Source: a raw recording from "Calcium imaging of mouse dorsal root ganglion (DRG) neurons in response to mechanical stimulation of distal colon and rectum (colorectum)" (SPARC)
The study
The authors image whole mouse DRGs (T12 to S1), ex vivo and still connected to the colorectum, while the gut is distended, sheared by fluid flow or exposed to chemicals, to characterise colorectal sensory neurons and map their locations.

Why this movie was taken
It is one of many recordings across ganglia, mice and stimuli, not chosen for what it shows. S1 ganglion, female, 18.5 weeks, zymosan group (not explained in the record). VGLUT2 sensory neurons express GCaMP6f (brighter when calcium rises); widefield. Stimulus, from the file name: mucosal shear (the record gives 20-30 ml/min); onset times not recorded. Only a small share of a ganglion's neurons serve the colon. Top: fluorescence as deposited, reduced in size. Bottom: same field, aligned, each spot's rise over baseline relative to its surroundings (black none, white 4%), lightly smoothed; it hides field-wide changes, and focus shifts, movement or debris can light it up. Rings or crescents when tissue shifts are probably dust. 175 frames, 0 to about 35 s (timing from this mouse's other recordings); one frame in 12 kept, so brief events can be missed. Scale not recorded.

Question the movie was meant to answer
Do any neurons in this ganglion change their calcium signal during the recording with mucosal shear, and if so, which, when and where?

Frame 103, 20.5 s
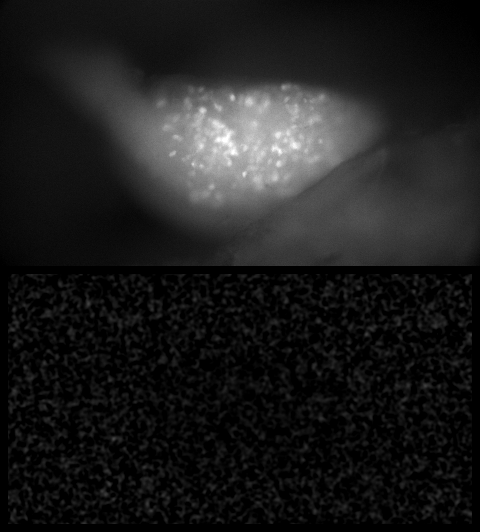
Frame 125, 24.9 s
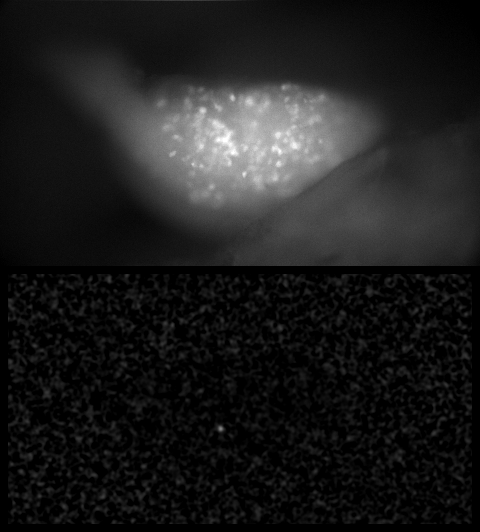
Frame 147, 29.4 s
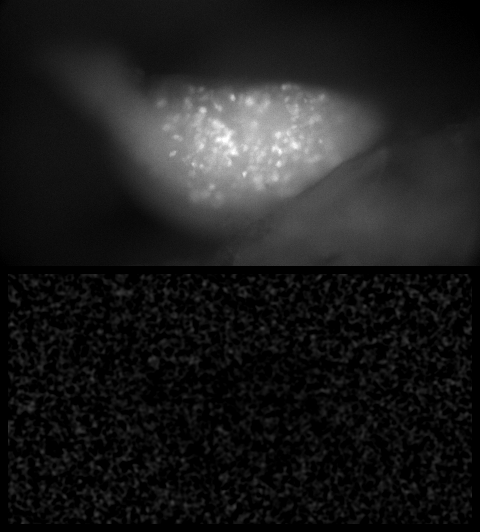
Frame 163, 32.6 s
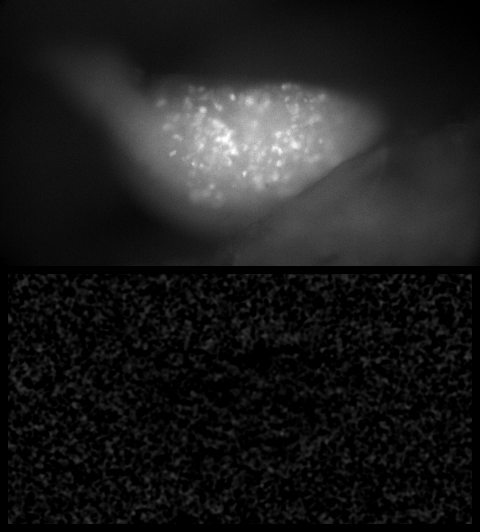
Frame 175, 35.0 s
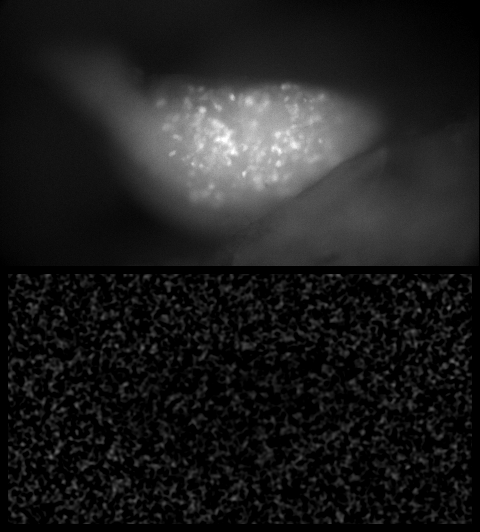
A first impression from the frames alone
A single neuron gives the only secure calcium response, in about three shrinking humps over about 7 s. Seen: a rounded, fixed signal emerges at about 23 s and is clear at 23.9, 24.9 and 25.9 s. It is near the grain at 27.0 s, then returns weakly at the same place at 28.0 and 29.0 s before fading by about 30.5 s. The earlier notes put the humps at about 3%, 2% and less; the third follows a slight tissue jolt at 28.2 s and is less secure. Inference: several volleys of spikes of falling strength, as an adapting afferent under uneven or continuing flow could give. Spontaneous bursting fits equally well because flow onset is unknown. Recruitment of one cell among scores suits the sparse colorectal innervation of S1.

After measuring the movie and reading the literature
One sacral neuron brightened once; flow link untested
In a recording made while fluid flowed along the gut lining, one faint nerve cell in a sacral ganglion brightened for about seven seconds and stayed dark in a recording with repeated gut stretch, but the flow times are unknown, only one flow trial exists, and the claimed three shrinking pulses are not proven.

What cannot be tested comes first. Flow onset was not recorded, there is one flow trial, and no flow-free control. Whether flow drove this cell is therefore open.

What is seen is real. In raw fluorescence one compact spot below the brightest cell cluster rises from about 22.7 s, plateaus at 24-26 s and nearly fades by 30 s. Its fitted peak is 4.5%. At 485 other positions the same measure never passes 0.98%. A stricter screen for compact events not explained by movement keeps this one spot of 146 candidates in the ganglion. The tissue moved at most 0.06 pixel over frames 111-140. The event spans about 35 consecutive kept frames of the raw panel, so excerpting did not make it.

Three shrinking humps are not secure. The third peak is not below the second, and each rebound is about one standard error. One test favours humps (p=0.046), two do not (p about 0.3), and a 1% dip would be caught only about half the time. Smoothing of noise could produce the shape. A weaker event at 10 s at the same place is suggestive only.

The second recording of this ganglion helps, with limits. The spot is found there with a local image match of 0.998, and four lasting tissue shifts fit the four-step distension protocol. The cell rises in none of the four steps, and an injected event of the same size is recovered. But no convincing distension responder was found anywhere in that movie, so it has no positive control, and the spot reads 0.4-0.9% lower at every step, which could hide a small response.

Across the three flow movies opened, compact events occur in two: one cell here, two in L1, none in T12. They also occur in distension movies, so they are not a mark of flow.

Responding to flow and not stretch is the published definition of a mucosal afferent, and the nearest paper puts 19.7% of S1 colorectal afferents in that class (PMC6513768). The simplest reading is one more such cell, at about even odds. Firing unrelated to flow is the main rival, at about one in three. The rise outlasts a single-spike transient of 1.31 s, so several spikes are inferred. If the jolt near 6 s marks flow onset, a 17 s delay would be odd. Little is new: one possible cell with uncertain timing. The full-rate file, valve log and repeat trials would settle it.

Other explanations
(1) Ongoing or spontaneous firing unrelated to flow, about 35%. For: one event, unknown onset, possible 10 s event, zymosan group, compact events outside shear too; spontaneous DRG activity occurs in inflamed mice (PMC11017743). Against: silent for 35 s in the distension movie, weak evidence against rare bursts.
(2) Afferent from another tissue, or a side effect of perfusion, about 12%. For: most S1 neurons do not serve colon. Against: no tissue displacement at the start.
(3) Movement, focus, debris or dust, about 3%. Against: fixed round shape, <=0.06 px shift, motion R2 0.08.
(4) Separate volleys of falling strength rather than one train with a tail: undecided; one of the tests favours it at p=0.046, two do not.

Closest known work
PMC6513768 (opened), the nearest: same group, indicator, ganglia, both stimuli; 791 afferents, 8.3% in S1; S1 classes 19.7% mucosal, 34.8% LT muscular, 45.5% HT muscular. Differs: other mice, 100 frames/s, 27 s recordings, computer-controlled stimuli. Left as new: one further possible S1 cell, with uncertain late timing.
PMC7991386 (opened): same class definitions and a similar two-stimulus protocol; other mice.
PMC11017743 (opened in part): spontaneous DRG activity with GCaMP6s in inflamed mice; different indicator, ganglion and tissue; basis of the main rival.
PMC6288476 (not opened): review of colorectal spinal afferents.

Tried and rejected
Motion or focus as cause: rejected. Three humps: one test p=0.046, two about 0.3; not accepted, power stated. Third hump smaller than second: rejected on display values. Rise at 32-33 s: coincides with a jolt of about 0.5 px and ranks at the 98.8th percentile, treated as artefact. Jolts near 6 s in the main and T12 movies as flow onset: suggestive only. Looking for a distension positive control in the same ganglion: none convincing, which lowered my main reading from 65% to 50%. The first ranking run crashed and was repeated; in other movies that ranking was dominated by image borders, so a check masks them. The two larger maxima in a check at (220-229, 216-223), timed 7-8 s, lie outside the somata and match the crescent. Responders plotted in a check were hand-picked; a check replaces them for counting.

